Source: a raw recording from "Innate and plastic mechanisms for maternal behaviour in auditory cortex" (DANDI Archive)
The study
The authors image calcium in excitatory or inhibitory neurons of the auditory cortex of female mice while playing pure tones, recorded pup distress calls, and calls morphed to be faster or slower. Virgin females are co-housed with a mother and litter and tested for pup retrieval. 'Prototypical' calls have the most common interval between syllables.

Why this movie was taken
It is one of many recordings collected to compare responses to sounds at stages of co-housing (for this mouse: naive baseline, first retrieval, 24 h later). Mouse NV28 (C57BL/6), a virgin female, was imaged in vivo 24 h after she first retrieved pups. Prototypical and non-prototypical calls were played; the session name lists j1a and j3a (non-prototypical) and j8a (prototypical). Sound times are not stored. One grey panel: two-photon imaging of a calcium indicator (type not recorded) in inhibitory neurons; a cell brightens as calcium rises with firing. The clip is a 59 s excerpt (232 frames, about 0.26 s apart; raw frames 388-621 of 1220), smoothed with a 3-frame running mean (0.8 s), so fast events are blurred. No correction for motion or bleaching; fixed contrast; scale not recorded; orientation uncertain. It was not selected for its content and may be uneventful.

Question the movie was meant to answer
Do inhibitory neurons in the auditory cortex change their calcium signal while pup calls are played, and if so which cells and when?

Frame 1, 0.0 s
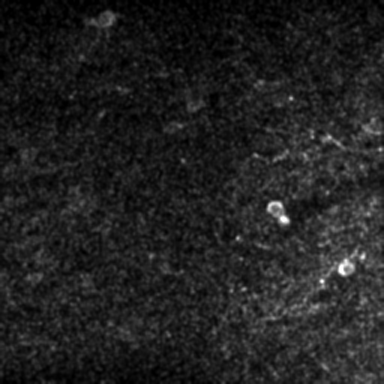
This is a sparse population of inhibitory interneurons in the auditory cortex of a living mouse, scattered among excitatory neurons that carry no indicator and so stay dark. In other work, cortical interneurons are driven by thalamic and local excitatory input and release GABA onto their neighbours, shaping when and how strongly excitatory cells answer a sound. Firing opens voltage-gated calcium channels, so a spiking cell should brighten quickly and then fade as calcium is pumped out and the indicator unbinds it. The experiment asks whether these cells change their firing to pup calls with typical or altered syllable timing, one day after this virgin female first retrieved pups.

At the start, two somata stand out, each a bright cytoplasmic ring around a darker nucleus, as in healthy cells whose indicator stays out of the nucleus. One touches a compact, brighter body, perhaps a thick dendrite or part of another cell. The other lies along thin, beaded processes, probably its own dendrites or axon. A dimmer ring-shaped soma lies far from this pair, and fine neurites cross the neuropil. One frame cannot separate recent firing from high indicator expression or resting calcium, so this is only the reference for later changes.

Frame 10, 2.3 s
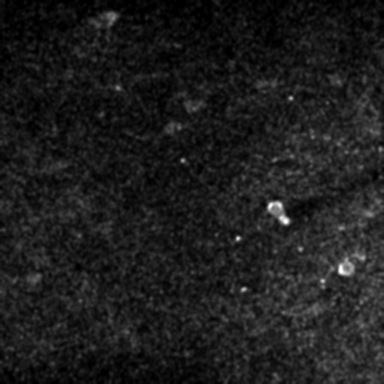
Neither prominent interneuron shows a clear calcium transient. The soma joined to the compact body stays nearly steady, while the one lying along the processes dims only slightly, so neither gives evidence of a new burst of firing.

The larger change is in the neurites. The beaded processes beside the second soma, and those crossing the neuropil above the pair, stay visible until about 1.5 s, then fade together by 2.3 s as the surrounding neuropil also dims. Falling calcium after shared activity in dendrites and axons could do this. A small shift in tissue depth is more likely, because other structures change the opposite way: several isolated puncta, probably neurites cut across or boutons, become clearer, while the distant soma loses its ring outline. In an awake or breathing animal, brain movement of a few micrometres can carry thin processes out of the plane while thicker somata remain in it. This fading therefore cannot be read as a response to the calls.

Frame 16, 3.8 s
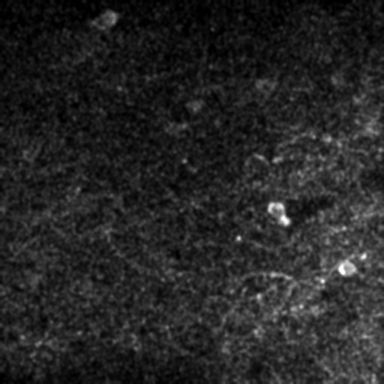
The tissue probably moved further out of its starting plane and then returned, bringing fine interneuron neurites back into view. Processes beside the second soma nearly vanish by 2.8-3.1 s, while a punctum appears below that cell and is lost again by 3.3 s. The first soma dims by about a sixth at the same time and most isolated puncta weaken, which a change in depth explains better than calcium. An arching neurite then emerges, followed by beaded branches there and above the pair by 3.8 s, as both somata recover.

Real activity probably adds to the return, because by 3.8 s the diffuse neuropil has begun to brighten over much of the field, and a small shift in depth should change such a mixed signal little. In other work, movement and arousal change the firing of many cortical interneurons, so motion and real activity can coincide. The second soma also looks fuller and brighter, but a different cut through its cytoplasm could explain this. No clear somatic transient or call response is established.

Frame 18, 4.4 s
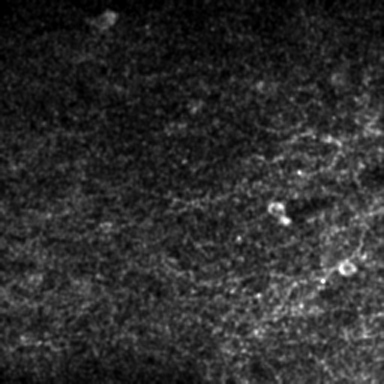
Interneuron neurites over much of the cortex are probably sharing a brief burst of activity. The diffuse neuropil brightens across nearly the whole field and at 4.4 s is at its brightest so far, with beaded processes lit within it beside the second soma and above the pair. A shift of a few micrometres should hardly alter a diffuse neuropil signal, so calcium entering many axons and dendrites is the better explanation. In a recording of this same field during tones, similar flashes recur about every 5 s, as sound-driven activity would.

The brain also moves a little. The second soma opens from nearly filled at 3.8 s to a clear cytoplasmic ring around a dark nucleus, which fits a cut nearer the middle of its nucleus. The arching process fades, while a thin branch rising beside this soma and the stretch to a bright bead become clearer, probably its own dendrites or a fibre passing along it. Above the pair, a beaded neurite can be followed around a bend. Neither bright soma flares, and without sound times the flash cannot be tied to a call.

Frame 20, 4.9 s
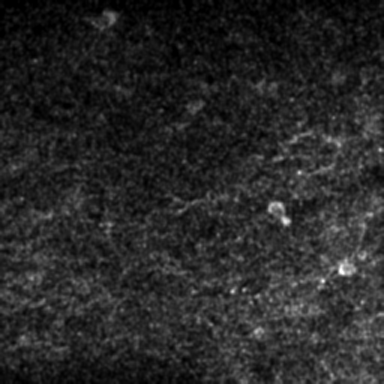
The imaging plane is probably still moving through these interneurons, back toward the cut seen around 2.3-3 s, with no sign of a burst of firing. The second soma's nucleus fills in by 4.9 s, undoing the clear ring of 4.4 s, but the cell does not clearly gain brightness. Its paired neighbour keeps an open ring, while the compact body beside it dims. A calcium rise confined to one cell's nuclear region is less likely than a cut nearer the edge of that nucleus.

The surrounding neuropil dims, and the branch rising from beside the second soma fades. Yet a forked neurite sharpens on the far side of the pair, and the distant soma regains its ring. A shared fall in calcium would not bring out new structures. Above the pair, the neurite can now be followed past its bend to the punctum noted at 4.4 s, so that punctum is probably a swelling or bouton on this process rather than a separate fibre.

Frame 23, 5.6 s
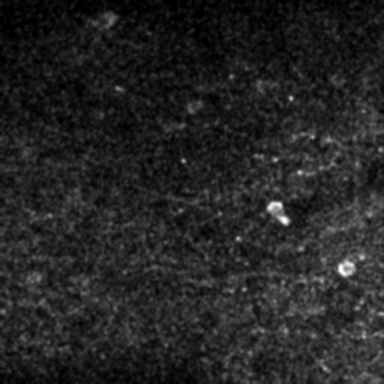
The interneurons are probably being cut at yet another depth, although a modest calcium rise in the two bright cells cannot be ruled out. Both somata brighten gradually by 5.6 s, and the second regains a clear cytoplasmic ring around its nucleus. Over the same interval the branch rising beside that soma breaks into puncta and disappears, its neighbouring bead fades, and the forked neurite becomes faint. Isolated puncta sharpen elsewhere and the distant soma blurs, much as at 2.3 s. A calcium rise alone would not rearrange neurites this way, whereas a plane passing nearer the middle of both bright somata could also brighten them.

The compact body beside the first soma lengthens and joins it through a broader bridge, brightening along with it. This favours a thick proximal dendrite over a separate cell, without proving continuity. With neuropil dimming around them, the two cells give no clear evidence of a shared response to a call.

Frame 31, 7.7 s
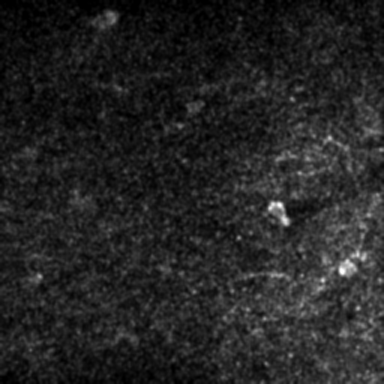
A small interneuron far across the field from the pair gives a candidate for firing, while neither bright cell bursts. This soma becomes compact and is about twice its resting brightness around 6.4-6.9 s, then fades toward a spot by 7.7 s. Isolated puncta elsewhere keep their usual brightness at the peak, so calcium entry explains the rise better than a passing optical cut, although its onset is mixed with the bright neuropil of the previous seconds.

The second soma's nucleus fills in by 6.7-6.9 s without a clear gain in brightness. From 6.9 s its rising branch returns, followed by beaded processes on its other side, and the arching neurite and the bent neurite above the pair reappear by 7.4 s. These fibres recover together as the neuropil starts to brighten again, so renewed calcium in the branches probably contributes.

Movement is also real here. By 7.4-7.7 s most isolated puncta dim together, as do the first soma and its attached body, which stay joined by a narrow neck. That fits a brief shift in depth and, again, a proximal dendrite.

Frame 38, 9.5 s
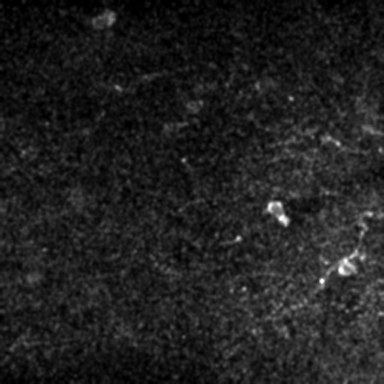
A long beaded fibre beside the second interneuron lights up along its length, probably because calcium rises in it together with other neurites. From 7.9 s the rising branch, the stretch along the soma's edge and the bright bead join up, and by 8.2-9.0 s the fibre extends well past the bead as a beaded tail, which fades by 9.5 s while the part near the soma stays bright. The neuropil brightens over much of the field at about 8 s and then dims, and nearly all local changes are in the same direction. A change in depth should instead dim some structures as it reveals others.

The pieces noted separately before probably belong to one process: either dendrites leaving opposite sides of this cell or an axon running across it. The soma itself does not brighten with the fibre, which slightly favours an axon passing by. The bead outlasts the tail, as a bouton that fires on or clears calcium slowly might.

The arching neurite disappears by about 8.7 s, so not every neurite shares one time course. A small depth shift may still add to this, and no call response is established.

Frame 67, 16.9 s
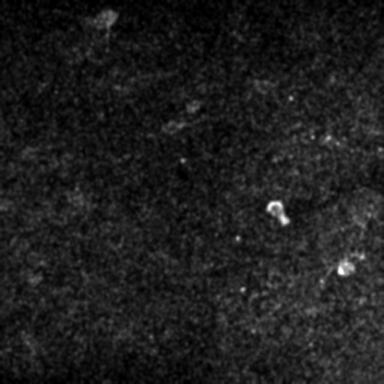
The fibre along the second interneuron is probably active in repeated bursts. Its bead and long tail are clear at 10.8, 13.3 and 15.6 s but weak or lost at 12.0, 14.3 and 16.9 s, while the soma beside it changes little and isolated puncta do not brighten and dim in step. Tissue moving in depth should affect its neighbours too, so calcium confined to this process is the better explanation. The mismatch with the soma favours an axon passing by, although dendrites can also carry local calcium. Neurites above the pair also come and go, partly in step. By 16.9 s the bead has dimmed with the surrounding neuropil.

The first soma and its attached body brighten together by up to about a third around 13.3-13.6 s and are back to their usual level by 16.9 s. The cell keeps the same profile as it brightens, so a small burst of firing is more likely than a different cut, and the wider outline probably follows from the extra brightness.

The distant soma now shows a thin process leaving it, probably a dendrite. Without sound times, none of these rises can be tied to a call.

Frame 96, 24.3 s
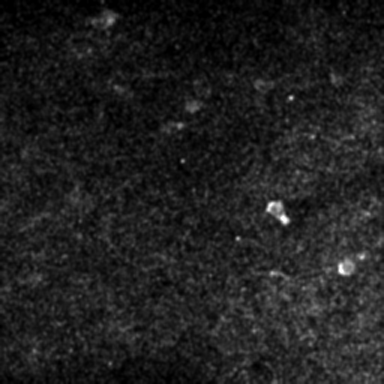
The interneurons probably went through another excursion in depth rather than a shared pause in firing. Around 19.5 s both bright somata dim together, and so does the body attached to the first. The first cell recovers by 20.5 s, while the second regains its brightness and clear ring only by 21.8 s. A shared fall in calcium could dim both, but it would not bring out the punctum that appears below the second cell at 19.5-20.5 s, just as that cell's neighbouring bead weakens and disappears. The bead returns at 21.8 s as the punctum is lost. A punctum was also seen below this cell near 3 s, so the plane has probably revisited a similar depth.

By 24.3 s the arching neurite is back, with a faint, thin continuation toward the second soma. It may therefore be one of that cell's dendrites, although the link is close to the noise. Neither soma rises clearly above its earlier level, so no call response is established.

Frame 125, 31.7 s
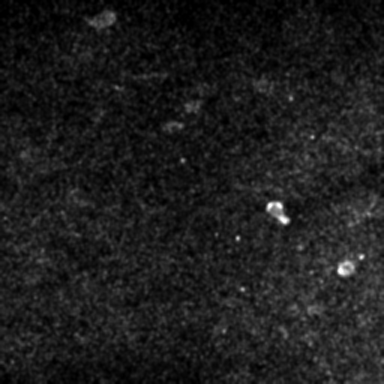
The first interneuron probably fires a small burst near 28.2 s. Its soma and attached body brighten together by about a third, partly fade by 29.2 s and are dimmer at 30.5 s, while the second soma shows no matching rise. The whole cell scales up with the same profile, as expected if calcium enters it, whereas a different cut should redistribute brightness between soma, nucleus and dendrite. An isolated punctum near the cell brightens at the same moment but others do not, so a small depth contribution remains possible.

A real depth excursion comes just before. At about 26.4 s the first soma, its attached body and most isolated puncta dim together, and the punctum below the second soma appears, as at 19.5 s. Part of the first cell's climb to 28.2 s is recovery from this dip, but it overshoots its usual level.

The arching process brightens with the neuropil around 25 s and is gone by 26.9 s. It does not return when the plane recovers, which favours falling calcium over a lost cut. Its faint link toward the second soma does not recur, so its assignment to that cell stays unsupported. No call response is established.

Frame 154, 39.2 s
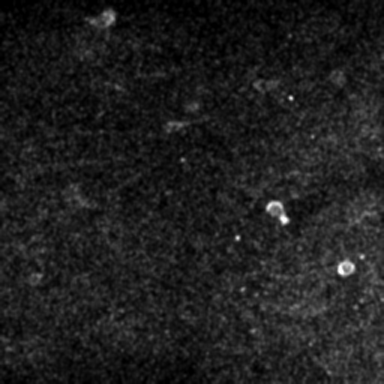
The distant soma probably fires a burst at the start of this interval. It brightens about 1.7-fold between 32.0 and 33.0 s, with a process beneath it lighting up in beads, then dims again by about 34 s. Neither bright cell near it in time shows such a jump, and the fast rise and slower fall are what calcium entry and clearance would give.

Near 35.3 s beaded processes light up on both sides of the second soma, most clearly its bead, and weaker ones appear above the pair, with little change in isolated puncta. The second soma itself does not brighten, and its nucleus looks partly filled. Calcium in a passing fibre explains this best, with a small change in cut possible. The neurites mostly fade by 37.9 s, and the soma's clear ring returns by 39.2 s.

The first soma and its attached body are about a third brighter than usual around 36.6 s, then return to an open ring with a narrow neck by 39.2 s. The profile stays the same as it brightens, so this is probably another small burst, as at 28.2 s.

By 39.2 s the distant soma's process is clear and it remains somewhat brighter than at the start. No call response is established.

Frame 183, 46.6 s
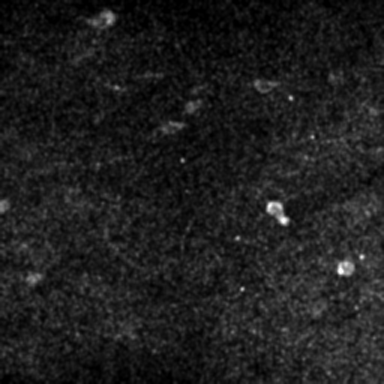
Several interneurons fire one after another. Around 39.7 s the second bright soma brightens by about a quarter, and a spindle-shaped soma with a tapering process, far from the pair, roughly doubles, as does, more weakly, a small soma beside it. All fade by about 41 s. The first bright soma does not join in, so a global brightness change is unlikely. The distant soma then brightens by more than half, peaking at 42.8 s and returning by 43.8 s.

The clearest burst is in a small interneuron on the opposite side of the field from the pair. It stays a faint ring or patch until 43.0 s, doubles within about a second, and looks filled from 44.0 to 45.1 s. It is back near its earlier level by about 46 s, with a weaker second rise at 46.6 s. The sharp onset and fall fit calcium entry during spiking and its clearance. It may be the cell that brightened at 6.4-6.9 s.

Other faint somata, above the pair and at the field's edge, also brighten between 43 and 46.6 s. Movement may shape some outlines, but staggered rises in separate cells are hard to explain by one shift in depth. Without sound times they cannot be called call responses.

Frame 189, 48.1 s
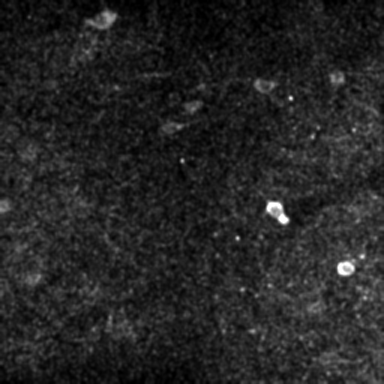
Many interneurons brighten together, so a shared rise in firing is the most likely event. The first soma and its attached body gain brightness from about 46.9 s, and the second soma follows from 47.4 s. By 48.1 s both somata are about 40% brighter. The distant soma, two small ring-shaped somata above the pair, the soma at the field's edge and the small interneuron that flared at 44.0 s all rise within the same second, and the neuropil brightens across the field. Isolated puncta keep their usual brightness on the whole, and almost nothing dims. One change in depth should not bring so many separate cells up at once, whereas common thalamic or local input, or arousal, could.

The second soma's filled nucleus reopens into a ring with brighter cytoplasm, so its cut may also have shifted slightly. The small flaring interneuron had faded close to its earlier level by about 46 s and now brightens again more weakly, which suggests repeated firing.

The rise has not yet declined. Its shared timing would suit a sound, but without sound times it cannot be separated from arousal or spontaneous network activity.

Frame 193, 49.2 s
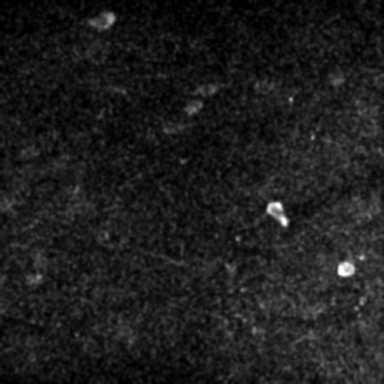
The shared brightening has ended in most cells but persists in the second bright interneuron. The first soma falls back to its usual brightness between 48.6 and 48.9 s, and the distant soma and two small ring-shaped somata above the pair fade over the same interval. The second soma has lost only a few percent by 49.2 s, so it probably keeps firing or clears calcium more slowly.

Part of the fall comes from a shift in depth. By 49.2 s the isolated puncta around the first soma dim together, that cell's attached body narrows into a tapering stalk continuous with its soma, and the second soma's ring fills in. The abrupt drop of the first soma, within about a quarter of a second, is also faster than its rise, as a moving cut would make it. The tapering stalk strengthens the case for a proximal dendrite.

Another small soma above the pair becomes clearer by 48.9-49.2 s, and a thin, straight neurite emerges away from the pair. The beaded branch rising beside the second soma appears briefly at 48.4-48.9 s and then weakens, leaving its bead. Calcium clearance and movement are therefore mixed here, and no call response is established.

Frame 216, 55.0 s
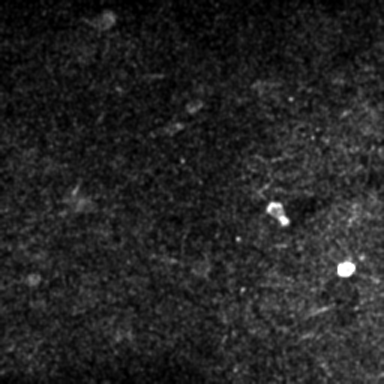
The second bright interneuron now gives the strongest evidence yet for a burst of firing. From 50.2 to 54.3 s its soma holds a fairly steady ring, then within about 0.8 s it brightens at least 1.5-fold across its whole profile, nucleus included. This jump is larger than its rises near 39.7 and 48 s, and saturation of the display both hides its true size and exaggerates the loss of the ring. In another recording of this field, made with tones, the same soma flares equally strongly while the first soma slips out of focus, so its brightness need not follow the depth of the plane.

The first soma and its attached dendrite-like body brighten only slightly. Neuropil brightens around the pair and, more weakly, across the field, and neurites emerge above the first soma and beyond the second, so shared neurite activity accompanies the burst, perhaps with a little movement. The bright neuropil leaves a dark round patch beside the second soma, probably an unlabelled cell body or a vessel. Far across the field, a diffuse soma and the small interneuron active at 44.0 s have been brightening since about 53.3 s.

The decay has not been seen, and without sound times the rise cannot be tied to a call.

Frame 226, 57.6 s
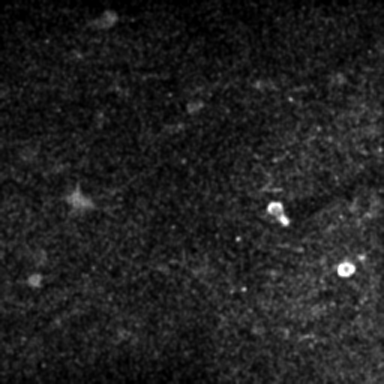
The second bright interneuron is probably clearing calcium after a burst, with a smaller second rise on the way down. Its soma stays saturated until 55.8 s and opens into a ring by 56.3 s. By 57.1 s the soma as a whole brightens again and the nucleus partly refills, then a clear ring returns by 57.6 s with the cytoplasm still bright. Because the total signal rises together with the refilling, further firing explains it better than a changed cut alone.

The first soma and its attached dendrite-like body also brighten, reaching about 1.6 times the soma's usual level at 56.1-56.3 s, its strongest rise in the clip, and fall from 56.6 s. The cell keeps its profile as it brightens, so it probably fires too. It peaks about half a second after its neighbour, as cells driven by shared input but firing for different times might. A short neurite above it appears at 56.8-57.1 s and fades by 57.6 s.

Far across the field, the diffuse soma brightens near 55.6 s and again at 57.1-57.6 s, when it takes on a star shape with tapering processes, probably a multipolar interneuron. Its changing outline suggests movement as well as firing. Without sound times, none of this can be linked to a call.

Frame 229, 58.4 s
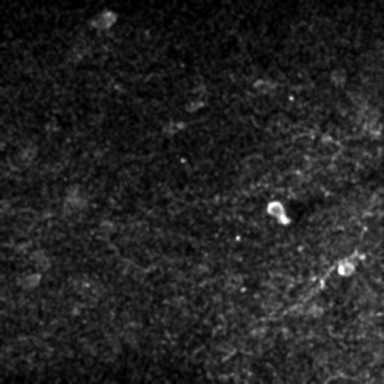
The second bright interneuron has largely cleared its calcium. Its strong ring at 57.6 s weakens from 57.9 s, and by 58.4 s the soma is close to its pre-burst brightness, about 3 s after its peak. The second rise at 57.1 s lengthened that fall, so it is not a clean decay from one burst. The profile looks partly filled at 58.4 s, so a small change in cut may contribute, and a fibre now bright along the soma's edge also alters its outline.

Beaded fibres beside this soma brighten at 58.1 s and form a long, forking path by 58.4 s, the same course as the fibre active earlier. They brighten as the soma dims, which favours an axon or dendrite of another cell passing over or under it rather than this cell's own dendrites. Isolated puncta keep roughly their usual brightness or are slightly brighter, so calcium in the fibre is likely, though movement may help.

The first soma opens into a clear ring continuous with its attached process, neurites reappear above the pair as neuropil brightens there, and the star-shaped soma fades. Activity has thus passed from the somata to a different set of neurites. No call response is established.

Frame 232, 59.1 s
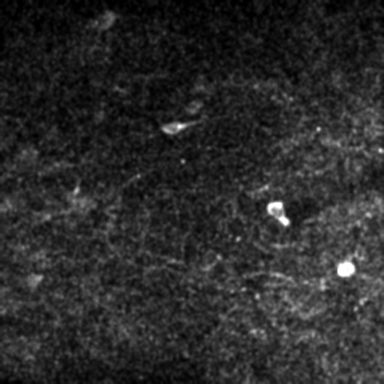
Several interneurons brighten together as the excerpt ends, probably in another shared bout of firing. The second soma climbs from 58.6 s and nearly saturates by 59.1 s. A spindle-shaped soma with a tapering process above the pair more than doubles within half a second. The small interneuron active at 44.0 s, the star-shaped soma and the soma at the field's edge also rise, and the neuropil brightens until it is about as bright as in the flash at 4.4 s. The first soma and its attached process change little. Rises in scattered cells with almost nothing dimming fit common input or arousal better than a shift in depth.

The spindle-shaped soma was already in focus, with the same process, when it brightened near 40 s. It is therefore probably firing again rather than entering the plane, and its shape suggests a bipolar interneuron.

The forking fibre fades as the arching neurite emerges, and at 58.6-58.9 s the arch meets it near the bead and continues faintly far across the field. It may be a branch of that fibre or merely cross it. Some movement may accompany these changes. The decay is unseen, and no call response is established.

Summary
Cortical inhibitory neurons take thalamic and local excitatory input and release GABA onto neighbours. Firing lets calcium in, so a spiking cell should brighten quickly and fade as calcium is cleared. In this movie, much of the change is probably real activity. The neuropil brightens across the field at 4.4, 8, 48 and 55.6 s and at the end, lighting thin neurites with little dimming elsewhere, and one beaded fibre repeatedly brightens until about 16 s while neighbouring structures stay steady. Brief shifts in depth also occur, near 3, 4.9, 7.7, 19.5, 26.4 and 49.2 s, when isolated puncta and often the first bright soma dim together.

Several cells probably fired. The first bright cell rises by about a third near 13.5, 28.2, 36.6 and 48.1 s, and by more than half at 56.3 s, keeping its profile. The second rises by about a quarter at 39.7 and 48.4 s, then saturates at 55.0-55.8 s, is near baseline by 58.4 s and rises again at 59.1 s. The distant soma flares at 33.0 and 42.8 s, a small cell across the field at 44.0-45.1 s, and a spindle-shaped cell at 40 and 59.1 s.

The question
The movie answers this only partly. Yes, some inhibitory neurons and many neurites change their calcium signal while calls are being played, at the times above, sometimes one cell at a time and sometimes together (48, 55-56 and 59 s). Whether calls drove them is not shown. In a tone recording of this same field, field-wide flashes recur about every 5.1 s, so this tissue probably does respond to sound. Here, several of the larger field-wide rises (4.4, 14.3, 24.8, 44.8, 55.6 s) fall roughly 10 s apart, which would suit regularly spaced calls. That rhythm is weak, other rises do not fit it, and call recordings from this mouse's other field and from another mouse show no consistent match. Without sound times, call-driven, spontaneous and arousal-linked firing cannot be separated, nor prototypical from non-prototypical calls compared. The excerpt contains no earlier session, so effects of co-housing cannot be judged.

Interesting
1. The second bright cell flares at 55.0 and 59.1 s as neuropil and other interneurons brighten. Shared sound input or arousal might drive this; in auditory cortex, arousal can raise or lower the activity of individual somatostatin and other neurons [PMC10216262]. Confidence in real firing is moderate to high, since in the tone recording this cell flares while its neighbour slips out of focus. Sound times with running and pupil records would separate the causes.

2. The spindle-shaped soma brightens at 40 and 59.1 s with the same tapering process, and flares in the tone recording too, so it is probably an active cell in the plane rather than one drifting into it (moderate confidence). Its bipolar shape fits a VIP interneuron, but bipolar interneurons express varied peptides [PMC4067953], so confidence in subtype is low. Later staining for VIP would test this.

3. The first cell's attached body brightens and dims with its soma and tapers into it at 49.2 s. It is probably a thick proximal dendrite (moderate confidence). A high-resolution stack would test continuity.

